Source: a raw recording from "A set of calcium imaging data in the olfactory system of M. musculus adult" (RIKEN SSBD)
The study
In vivo two-photon GCaMP imaging of olfactory sensory neurons, their axon terminals in the bulb, and mitral/tufted cells in adult mice. The collection was made to compare activity during nasal airflow (natural breathing, artificial sniffing or continuous flow) and during odors at several dilutions.

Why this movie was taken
It is one odor recording of many: phenethylamine, 1:1000 (dilution inferred from the file name), in a living tracheotomized mouse with artificial sniffing, one cycle per 0.6 s (inferred). GCaMP3 reports calcium in mitral/tufted cells, probably their dendrites in glomeruli (inferred). Both panels show the same 509 x 509 µm field. Left: fluorescence in gray. Right: dF/F against the 48-53 s mean; black no change, red +30%, yellow +80%, white +150% or more, blue -25%, cyan -50%. The 88 frames, 0.429 s apart, cover 39.9-77.3 s of an 81 s recording. Odor times are not recorded; onset near 55 s is inferred from other trials. A 3-frame running mean blurs timing; motion and bleaching are uncorrected; single sniffs are not resolved, and flicker or banding may be aliasing.

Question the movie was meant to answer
Does mitral/tufted calcium signal change around the presumed odor period, and if so where, when, in which direction and for how long?

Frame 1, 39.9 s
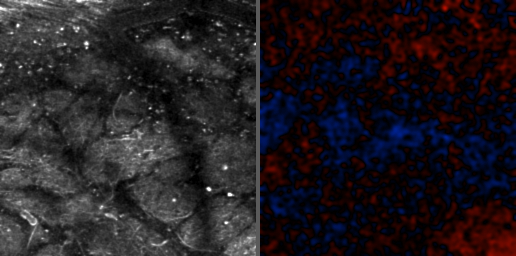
Mitral and tufted cells, the output neurons of the olfactory bulb, are being watched at rest. The rounded, finely textured domains, separated by darker borders, are probably glomeruli filled with their GCaMP3-labelled dendritic tufts; the bright curved strands look like larger dendrites or other processes. In each glomerulus, axons of sensory neurons sharing one receptor type release glutamate onto these tufts, while local interneurons add inhibition, so output can rise or fall. Because the mouse is tracheotomized, artificial sniffs rather than breathing draw air across the nose, and airflow alone can drive sensory neurons. Phenethylamine is a volatile amine; in other work, trace amine-associated receptors, notably TAAR4, detect it with high sensitivity and feed a small cluster of dorsal glomeruli. Whether those glomeruli lie in this field is unknown.

About 15 s before the presumed odor, no glomerulus stands out as strongly active. Calcium is slightly below the 48-53 s reference across a band of central glomeruli and slightly above it in one peripheral group and a diffuse zone at the opposite edge. These weak, broad differences may reflect ongoing airflow-linked activity, but slow drift, or scan lines meeting different sniff phases, could produce the same pattern.

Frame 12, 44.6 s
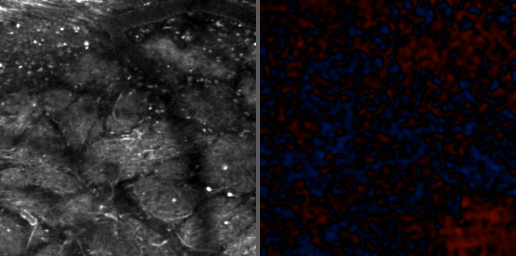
Mitral and tufted cell output stays at a low, fluctuating baseline, with no glomerulus switching on or off about 10 s before the presumed odor. In the central glomeruli, calcium rises slightly above the reference within a second of the earlier dip, then wavers either side of it and is again slightly low at 44.6 s. So the central dip in my first note was not a stable resting difference, and slow drift explains it poorly.

Rhythmic airflow probably contributes: each sniff can mechanically excite sensory neurons, which then depolarize the mitral and tufted tufts. But a 0.6 s cycle sampled every 0.429 s would appear as a false beat of about 1.5 s, so this wavering cannot give the true rhythm.

The corner glomeruli and the elongated one near the vessel-like dark band stay more often slightly above reference. That could be stronger tonic drive there, or bleaching or a small focus shift before the reference period. A later odor response must clearly exceed this variation.

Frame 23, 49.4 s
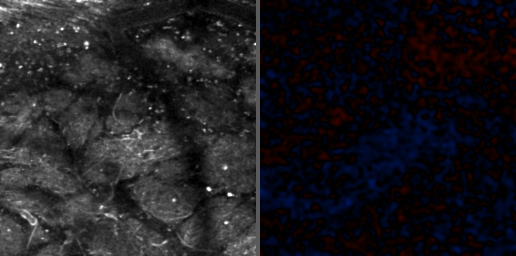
Mitral and tufted cells remain in their pre-odor state, with dendritic calcium fluctuating weakly and no glomerulus entering a sustained response. The large central glomerulus, crossed by bright dendrite-like strands, is above reference at 45.5 s, slightly below at 46.3 s, above again by 46.8 s and below at 49.4 s. Such quick reversals fit airflow-linked input better than bleaching, though the smoothing and sampling hide the true rhythm and size.

Glomeruli do not fluctuate together: the elongated one near the vessel-like band is above reference at 46.3 and 49.4 s, while the central one is low. Different receptor inputs and local inhibition could give each glomerulus its own sniff timing, but line-by-line scanning also samples them at different sniff phases.

The corner glomeruli, still raised at 47.6 s, are near reference by 49.4 s. Because 49.4 s lies inside the reference window, this return is partly built in and does not show that their drive stopped.

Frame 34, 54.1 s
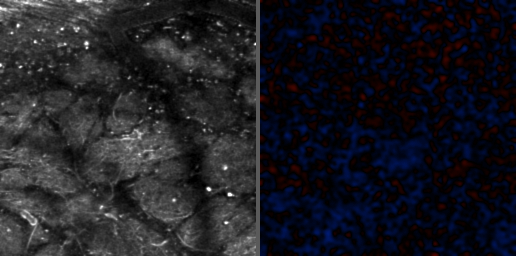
Mitral and tufted cells stay at their pre-odor baseline to within about a second of the presumed onset. Their dendritic calcium rises and falls weakly, with no glomerulus holding a change. The large central glomerulus is low at 49.4, 51.1, 52.4 (partly) and 54.1 s and near reference between. That spacing of about 1.5 s matches the false beat expected from 0.6 s sniffs, strengthening the case for airflow-locked input, although pulsation or tissue movement could alias similarly.

The elongated glomerulus near the vessel-like band runs roughly opposite, raised at 49.4 and 51.1 s and low at 50.2 and 51.9 s. This need not mean mutual inhibition, because scan lines probably reach the two a sizeable fraction of a sniff apart.

The lower-left glomeruli rise slightly at 53.2 s and fall below reference by 54.1 s. Such a brief reversal resembles earlier ones, so it is not evidence of odor-evoked excitation or suppression.

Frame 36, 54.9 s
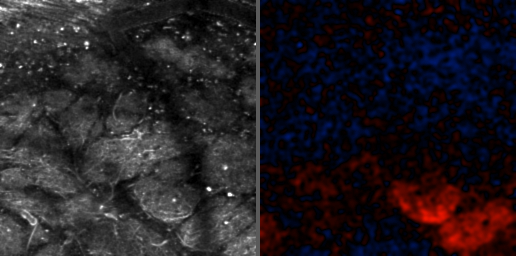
Mitral and tufted dendrites in two adjacent glomeruli begin the first clear response, close to the presumed odor onset. Calcium in the oval glomerulus and its neighbour nearer the corner is near baseline at 54.5 s; at 54.9 s it averages about 10% and 15% above it, reaching 25-30% at the oval's far side, well beyond earlier fluctuations. The rise stays inside the glomerular outlines, as expected if phenethylamine drives sensory axons to release glutamate onto the shared tufts. Movement fits less well, since nearby structures stay in place. The three-frame mean may start this rise early and understate its size.

Neighbouring tissue in the same rows stays near or slightly below reference. Whether other glomeruli are unresponsive is still open: if scanning runs toward the responding edge, odor arriving mid-frame would appear there first. That could also explain the oval glomerulus's stronger far side. In two other trials of this odor the same pair does not lead: by 54.9 s nothing has risen in one, and only both corners of this edge have in the other. A fixed order of recruitment is therefore unlikely.

The central glomerulus's weak rise at 54.5 s fits its earlier beat, and the slight dip around the elongated glomerulus is not yet evidence of inhibition.

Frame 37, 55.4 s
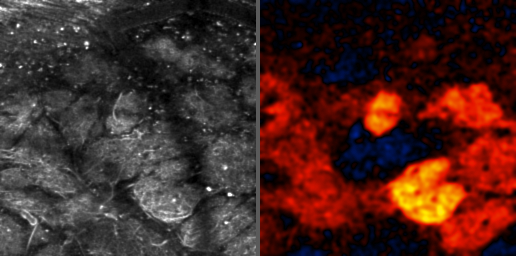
Phenethylamine has probably now recruited much of the field: within one frame, mitral and tufted dendrites in many glomeruli raise their calcium, each by its own amount. The oval glomerulus climbs from about 10% to 60%, with parts near 80%. The small one holding the curved dendrite-like strand jumps from baseline to roughly 50%, glomeruli on both flanks reach about 20-35%, and the corner glomerulus grows from about 15% to 26%. Such graded steps probably reflect receptor affinity and local inhibition, and at 1:1000 weaker-affinity receptors may be engaged too.

The response is therefore broad, and the apparent two-glomerulus lead could be odor arriving mid-scan, so the order of recruitment is unresolved. Two other trials rise across the same glomeruli at this same time, so the onset is tied to the trial clock, as an odor pulse would be.

The large central glomerulus stays slightly below reference between two strongly excited neighbours, with sharp borders, so excitation does not simply spread through tissue. Its dip could be lateral inhibition through periglomerular or short-axon cells, or reduced sensory input, but it resembles earlier beat dips and must persist to count. The elongated glomerulus rises only about 7%.

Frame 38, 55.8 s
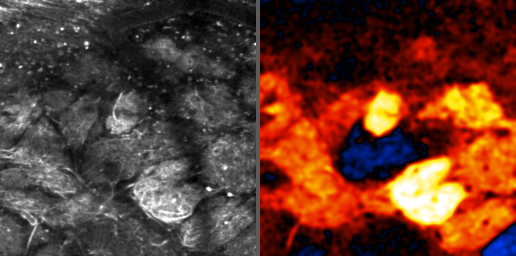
Mitral and tufted output now splits into strong excitation and probable suppression. Calcium reaches about 130%, and over 150% in places, in the oval glomerulus and 100% or more in the small strand-crossed one, while glomeruli on both flanks climb to roughly 50-70%. The corner glomerulus doubles to about 50%. Sustained glutamate release, with calcium and GCaMP3 signal accumulating over successive sniffs, would explain this; the running mean also stretches the rise.

The large central glomerulus falls further and more uniformly, to roughly -8%, and a new dip of about -16% appears at the extreme corner. Spanning two frames and deepening beside excited neighbours, the central dip now exceeds any earlier beat and looks like loss of ongoing activity. Periglomerular and short-axon inhibition could mediate it. Reduced sensory input is at least as likely: in other mice, suppressed mitral and tufted calcium was nearly always accompanied by a fall in glutamate release onto the same dendrites [PMC8059884]. Borders stay in place, arguing against movement.

Near the lower edge, a thin process brightens to about 20% within quiet tissue, probably a dendrite of an activated cell.

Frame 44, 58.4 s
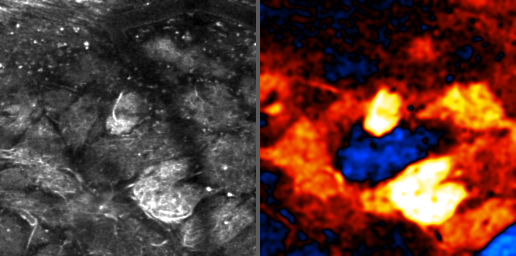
Mitral and tufted output has moved from shared onset to diverging time courses. The oval and strand-crossed glomeruli reach roughly 140-150% or more by 56.2 s; by 58.4 s the oval one has barely eased, while the strand-crossed one is down to about 115% away from its base. The display ceiling hides their true peaks. The glomeruli flanking the central one on the side away from the oval peak near 60-80% at 56.2 s, then decline to roughly 45%. The glomerulus across the dark band adapts fastest, from about 60% to 25% in 2 s. Receptor adaptation, presynaptic inhibition of axon terminals or growing local inhibition could produce this, and the odor may still be present.

The large central glomerulus instead deepens to about -14%, with parts near -20%, and the extreme corner to about -30%; both are nearly level by 57.5 s. The detector offset makes these falls look smaller than they are. Lasting well beyond one 1.5 s beat, they are now convincing suppression. They deepen while some neighbours already decline, so they do not simply mirror surrounding excitation; slow calcium clearance after reduced firing, or strengthening inhibition, may explain the lag.

A weaker dip, about -5%, emerges in dim tissue beyond the strand-crossed glomerulus. The thin lower process fades to about 10%, so its activation was brief.

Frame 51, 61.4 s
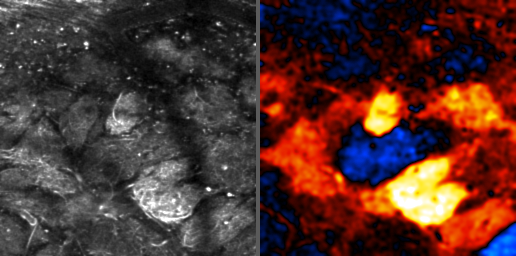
Mitral and tufted output enters slow, partial decline while suppression holds. In the strand-crossed glomerulus, dendritic calcium falls to roughly 85-100%. The oval one eases later and less, still about 115-150%, and the glomerulus flanking the strand-crossed one slips from about 66% to 53%. GCaMP3 normally decays within about a second after firing stops, so this gradual fall suggests continuing but weakening input, through receptor adaptation, presynaptic inhibition of axon terminals or slow odor clearance. The odor's end cannot be inferred.

The central glomerulus stays near -14% and the extreme corner near -28%. Their suppression has levelled off rather than relaxing with the excitation, so inhibition is probably sustained, or odor-reduced sensory input persists.

The elongated glomerulus, weakly excited at 58.4 s, fades toward baseline, while a shallow dip spreads through dim tissue beside it. That dip could be weak inhibition, but slow vascular changes or drift could also produce it.

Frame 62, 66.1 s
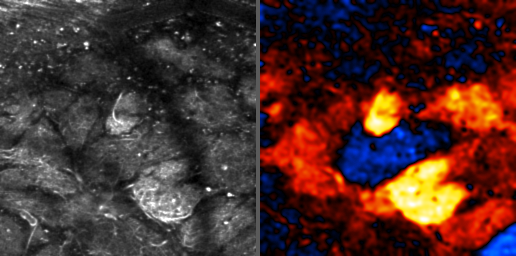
Mitral and tufted output settles from decline into a near-plateau, with excitation and suppression still side by side about 11 s after the presumed onset. Calcium in the oval glomerulus eases only to roughly 90-130%, while the strand-crossed glomerulus holds about 70% in its upper part and 100% at its base, and its flanking neighbour about 50%. Because GCaMP3 would clear much faster after firing stopped, sensory input is probably continuing, with adaptation and local inhibition now near a balance; lingering odor could also sustain it. A small glomerulus at the field edge does the opposite of adapting, climbing slowly from about 15% at 56.6 s to 30%, and it does so in two other trials too.

A small beat rides on this plateau: the glomeruli on the far side of the central one are slightly higher at 62.3, 63.6 and 65.3 s and lower between. The spacing again fits aliased sniffs, so each airflow cycle may still modulate their drive.

The central glomerulus stays near -14% and the extreme corner near -26%. Both have also lost most of their beat, which is about a third of its pre-odor size while that of excited glomeruli has grown. The suppressed cells therefore seem to have lost airflow-locked drive, as reduced sensory input or presynaptic inhibition would produce; strong inhibition of the cells themselves could also do it.

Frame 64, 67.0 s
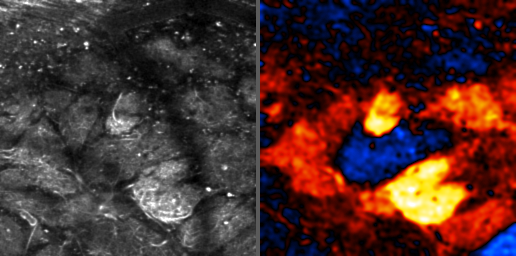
Mitral and tufted output holds its near-plateau, about 12 s after the presumed onset. Calcium in the upper part of the strand-crossed glomerulus slips from roughly 72% to 63%, and the glomerulus flanking it eases a little, while the oval one stays level or rises slightly. These small, opposite shifts are no larger than the earlier beat, so they probably reflect different sniff phases along the scan rather than a new divergence in drive.

Within the strand-crossed glomerulus, the part holding the base of the bright strand stays near or above 100%, higher than the rest. Dendritic tufts sharing one receptor input need not report equal calcium: local inhibition, tuft density or unresponsive out-of-focus signal could differ across the glomerulus. Two other trials of this odor show the same contrast, so it belongs to the tissue rather than to noise.

The central glomerulus stays near -13% and the extreme corner near -26%. Suppression shows no clear release, so the odor-evoked balance of input and inhibition probably still persists.

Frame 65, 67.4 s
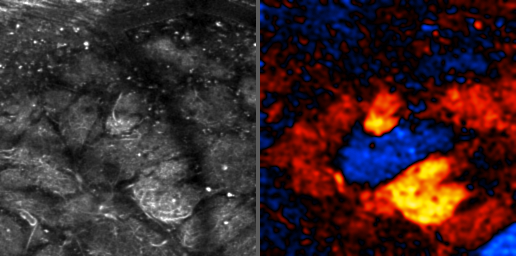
Mitral and tufted output leaves its near-plateau as excitation weakens across the field within one frame. Dendritic calcium falls in the oval glomerulus from about 100% to 65%, in the upper strand-crossed glomerulus from about 63% to 35%, and in the glomeruli flanking the central one by a smaller absolute amount. This drop exceeds the earlier beat and is shared by glomeruli that previously drifted separately, so a common loss of sensory drive is likely. Odor offset about 12 s after onset would explain it, with GCaMP3 clearing as glutamate release stops. A single weak sniff is unlikely, because in two other trials the excitation begins to fall within half a second of the same time.

The central glomerulus does not recover and is slightly lower, near -16%, while the extreme corner stays near -27%. If odor has ended, suppression is outlasting the first loss of excitation, perhaps through lingering inhibition or slow return of tonic firing. A thin, probably dendritic process bordering it keeps most of its signal, near 45%, so calcium is not falling equally everywhere.

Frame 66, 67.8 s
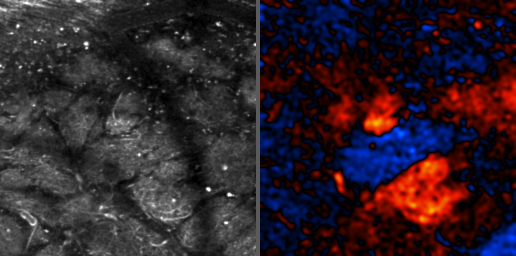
Mitral and tufted excitation keeps collapsing, so the fall at 67.4 s was not one weak sniff; odor offset, ending glutamate release, is now the best explanation. Dendritic calcium in the oval glomerulus halves within one frame, to about 30%. The base of the strand-crossed glomerulus drops from about 60% to 40%, and the corner glomerulus nears baseline. Falls this fast fit GCaMP3 clearing after firing drops, far quicker than the earlier adaptation, although the running mean blurs the true speed.

The glomeruli on the far side of the central one, about 15% a frame ago, reach baseline, probably because their weaker response had less calcium to clear.

Suppression starts to ease: the extreme corner shrinks and rises from about -27% to -17%, and the central glomerulus becomes slightly shallower, near -13%. Returning tonic firing could cause this, but the central change is still within the beat. The thin bordering process remains raised, near 33%, perhaps clearing calcium more slowly.

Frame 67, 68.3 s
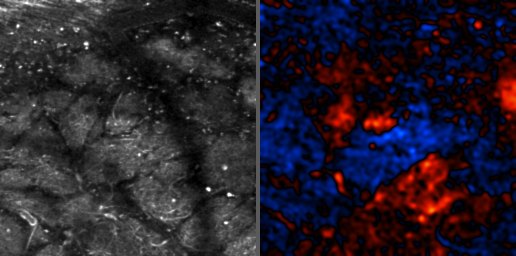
Mitral and tufted excitation is still draining away, but the two suppressed regions now recover at different speeds. The extreme corner, near -27% at 67.4 s, returns to about baseline by 68.3 s, while the central glomerulus eases only from about -16% to -10%, mostly in the half away from the vessel-like band. In the corner, tonic firing probably resumes as odor-driven suppression lifts; the central cells may face longer-lasting inhibition or slower return of sensory input. Two other trials show the same order, so the difference is not chance.

Calcium in the oval glomerulus falls to roughly 10-25%, leaving scattered foci near 45%, perhaps denser tufts or dendrites still clearing calcium. The strand-crossed glomerulus keeps about 20-35% only at its base, its upper part now near baseline. This uneven loss fits unequal starting responses, without requiring different clearance rates.

Shallow dips of about -5% spread through tissue on both sides of the central glomerulus, including some excited earlier. A post-odor undershoot is possible, but one frame cannot separate it from the sniff-linked beat.

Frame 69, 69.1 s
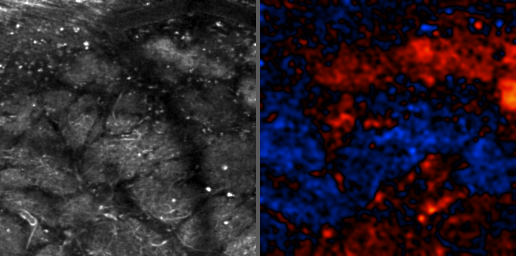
Mitral and tufted output begins a different pattern as the odor-driven excitation drains: calcium now rises in the elongated glomerulus near the vessel-like band and in a small one at the field edge. The elongated glomerulus climbs from about baseline to roughly 20-30% over two frames, and the edge one, which had been climbing slowly since early in the odor period, from about 27% to 37%, with its core near 50%. The elongated one was excited by about 25% early in the odor and had faded to baseline by 67.0 s, so this is a second rise. An off-response is likely, through release from inhibition, returning sensory input or rebound firing, because both rises appear at the same delay in two other trials. The rise also fills dim tissue between glomeruli in a band along the scan rows, so out-of-focus signal could contribute; one strong sniff or movement fits that repetition poorly.

Glomeruli excited earlier keep clearing calcium: the oval one retains mainly a strip near 40%, and the strand-crossed base drops below 20%. The shallow dips on both sides of the central glomerulus deepen slightly to about -7%, strengthening the case for a post-odor undershoot, while the central one eases to about -7%.

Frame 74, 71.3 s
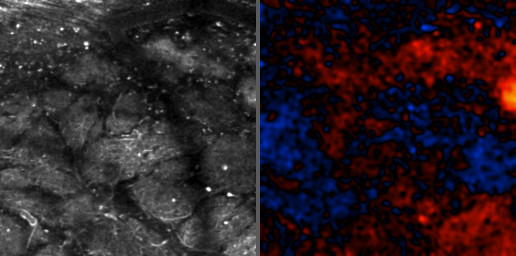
Mitral and tufted output in the large central glomerulus escapes suppression about 2 s after the presumed odor offset. Its calcium rises from about -7% to baseline by 69.6 s, dips to about -4% at 70.4 s, then settles near reference. Recovery with a returning beat suggests that airflow-driven tonic firing is resuming as inhibition fades or sensory input returns.

The corner glomerulus, near baseline at 69.1 s, climbs to about 15% by 70.0 s and stays raised through 71.3 s. The rise extends into the once-suppressed extreme corner, so rebound after suppression is possible. The elongated and edge glomeruli stay raised for over 2 s, outlasting one beat. That weakens the strong-sniff explanation, and borders stay in place, though a small focus change is not excluded.

Glomeruli on both sides of the central one remain near -5 to -7%, supporting a lasting undershoot, perhaps from sensory adaptation or lingering inhibition. The oval glomerulus's residual strip fades, as expected for continuing calcium clearance.

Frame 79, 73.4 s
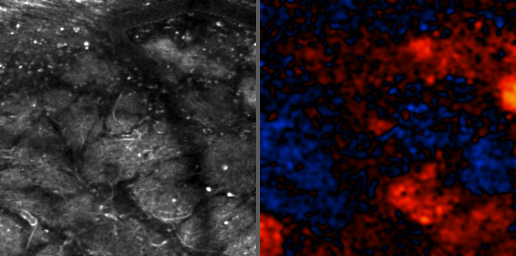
Mitral and tufted dendrites in the oval glomerulus become active again, about 6 s after the presumed odor offset. Calcium there creeps from near baseline to about 8% by 72.6 s, then doubles to about 16% by 73.4 s, reaching 30-40% in its brightest parts. Continuing clearance cannot explain this reversal.

A second glomerulus, at the opposite corner of the same edge, starts rising near 71.3 s and jumps from about 10% to 20% at 73.0 s, then holds. Tissue between them stays near reference and borders stay in place, so a field-wide scan or movement effect fits poorly. The oval glomerulus begins the same rise at nearly the same time in two other trials of this odor, and the opposite-corner one leaves its odor-period level there by 72-73 s. That points to a delayed consequence of the stimulus, such as residual odor or rebound excitation, rather than chance bursting of tufted cells.

The central glomerulus is slightly raised at 72.6 s and back near reference by 73.4 s, like the earlier sniff-linked beat. Its flanking glomeruli remain near -5%, while the elongated and edge ones stay raised after more than 4 s, so recovery remains specific to each glomerulus.

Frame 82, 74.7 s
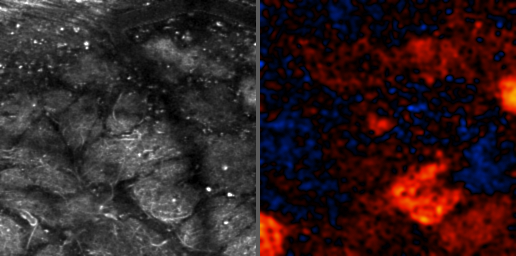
Mitral and tufted dendrites in the oval glomerulus keep gaining calcium steadily, from about 16% at 73.4 s to 26% by 74.7 s, with parts above 40%. The glomerulus at the opposite corner of the same edge also strengthens, from about 20% to 35%. Both rises have now outlasted a 1.5 s beat, so renewed firing is the better explanation.

A full return of odor fits poorly: the strand-crossed glomerulus is raised only at its base, near 17%, and the central one is slightly above reference instead of suppressed. Trace odor reaching only the most sensitive receptors or rebound excitation remains possible. Spontaneous tufted-cell bursting is less likely, because the oval glomerulus reaches 19-24% at this time in two other trials, where the opposite-corner one is also rising.

Recovery also diverges elsewhere. The undershoot eases to about -2% in the glomeruli on the far side of the central one, while the glomerulus across the dark band from it stays near -4%. The elongated glomerulus fades slightly, but the edge one stays strongly raised, so a shared change in airflow cannot alone explain them.

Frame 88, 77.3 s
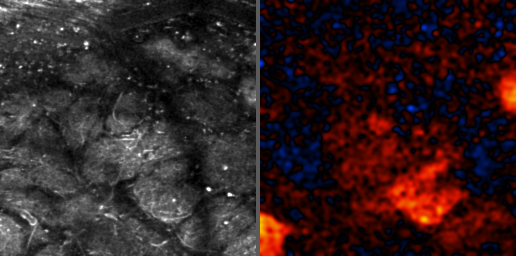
Mitral and tufted output does not return to its pre-odor state by the movie's end, about 10 s after the presumed odor offset. Calcium in the oval glomerulus levels off near 30%, with parts at 45-60%, while the opposite-corner glomerulus rises to about 55% by 76.0 s and stays near 50%. Such plateaus outlast GCaMP3 clearance, so firing probably continues, through trace odor or rebound. Two other trials end with the same map, including a 30-40% oval glomerulus, so slow drift and chance bursting explain it poorly.

The central glomerulus is raised to about 9% at 75.6 s, near reference at 76.4-76.9 s and raised again at 77.3 s. This beat, now at least as large as before the odor, suggests that airflow-linked drive has resumed there without clear remaining suppression. The elongated glomerulus fades to about 7% by 77.3 s while the edge one stays near 50%, so their late rises were not one shared response. The undershoot across the dark band also eases.

The presumed odor therefore evoked excitation and suppression lasting about 12 s, followed by recovery specific to each glomerulus.

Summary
Sensory axons sharing one receptor type release glutamate onto mitral and tufted dendrites in each glomerulus, while local interneurons can restrain them; GCaMP3 reports the resulting calcium. From 39.9 to 54.5 s, output fluctuated weakly, with a roughly 1.5 s beat that fits aliased 0.6 s sniffs. Calcium then rose in two glomeruli at 54.9 s and in much of the field by 55.4 s. The oval and strand-crossed glomeruli reached roughly 140-150% or more by 56.2 s, while the large central one fell to about -14% and the extreme corner to about -30%, both losing most of their beat. Excitation partly declined, fastest in the glomerulus across the dark band, then held a near-plateau from about 62 to 67 s, probably through adaptation balanced against continuing input. It collapsed from 67.4 s, consistent with odor offset. The corner returned to baseline by 68.3 s and the central glomerulus by 69.6 s, while some excited glomeruli undershot by about 5-7%. From 69 s, several glomeruli rose separately; at 77.3 s the oval one was still near 30% and the edge and opposite-corner ones near 45-50%.

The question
Yes: mitral/tufted calcium changes in both directions around the presumed odor period. Many glomeruli are excited from 54.9-55.4 s until collapse begins at 67.4 s, most strongly the oval and strand-crossed ones. The central glomerulus is suppressed from 55.8 s until about 69.6 s, and the extreme corner until about 68.3 s. The 55.8 and 66.1 s frames show the opposed responses; 69.1 and 77.3 s show uneven recovery. Two other trials of the same odor and field repeat the map, the signs and the onset and offset to within about half a second, so the response is locked to the trial. The answer is clear for place, direction and approximate duration, but partial overall: odor times are unrecorded, smoothing and scanning hide recruitment order, the display caps peaks, and without an airflow-only control the response cannot be pinned on phenethylamine itself.

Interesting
1. Suppression has its own time course. It holds while excitation declines, the corner recovers before the central glomerulus in all three trials, and the sniff-linked beat in both shrinks to about a third. Loss of airflow-locked sensory drive fits this, and other work found that suppressed mitral/tufted calcium is nearly always matched by less glutamate release [PMC8059884]; local inhibition is not excluded. The timing is fairly certain, its cause is not. Imaging sensory terminals or glutamate alongside mitral/tufted dendrites, with local GABA receptor block, would separate them.

2. Activity appears after the presumed offset. The elongated glomerulus rises again, the edge one, already climbing to about 30% during the odor, reaches about 50%, the opposite-corner one reaches about 50%, and the oval one reactivates. All four recur in the two other trials, where the opposite corner was first suppressed by about 12-15%, so a delayed link to the trial's stimulus is fairly certain and spontaneous bursting unlikely. Rebound, returning sensory drive or trace odor remains possible. Blank trials and an odor-concentration sensor would test it.

3. Calcium is uneven within the strand-crossed glomerulus: its base stays higher through the plateau and decay, in all three trials. Local inhibition, or different mitral and tufted contributions, could create subdomains, but tuft density or out-of-focus signal could too. Confidence is high in the pattern and low in its cause. Sparse, cell-type-specific labelling at several depths could resolve it.

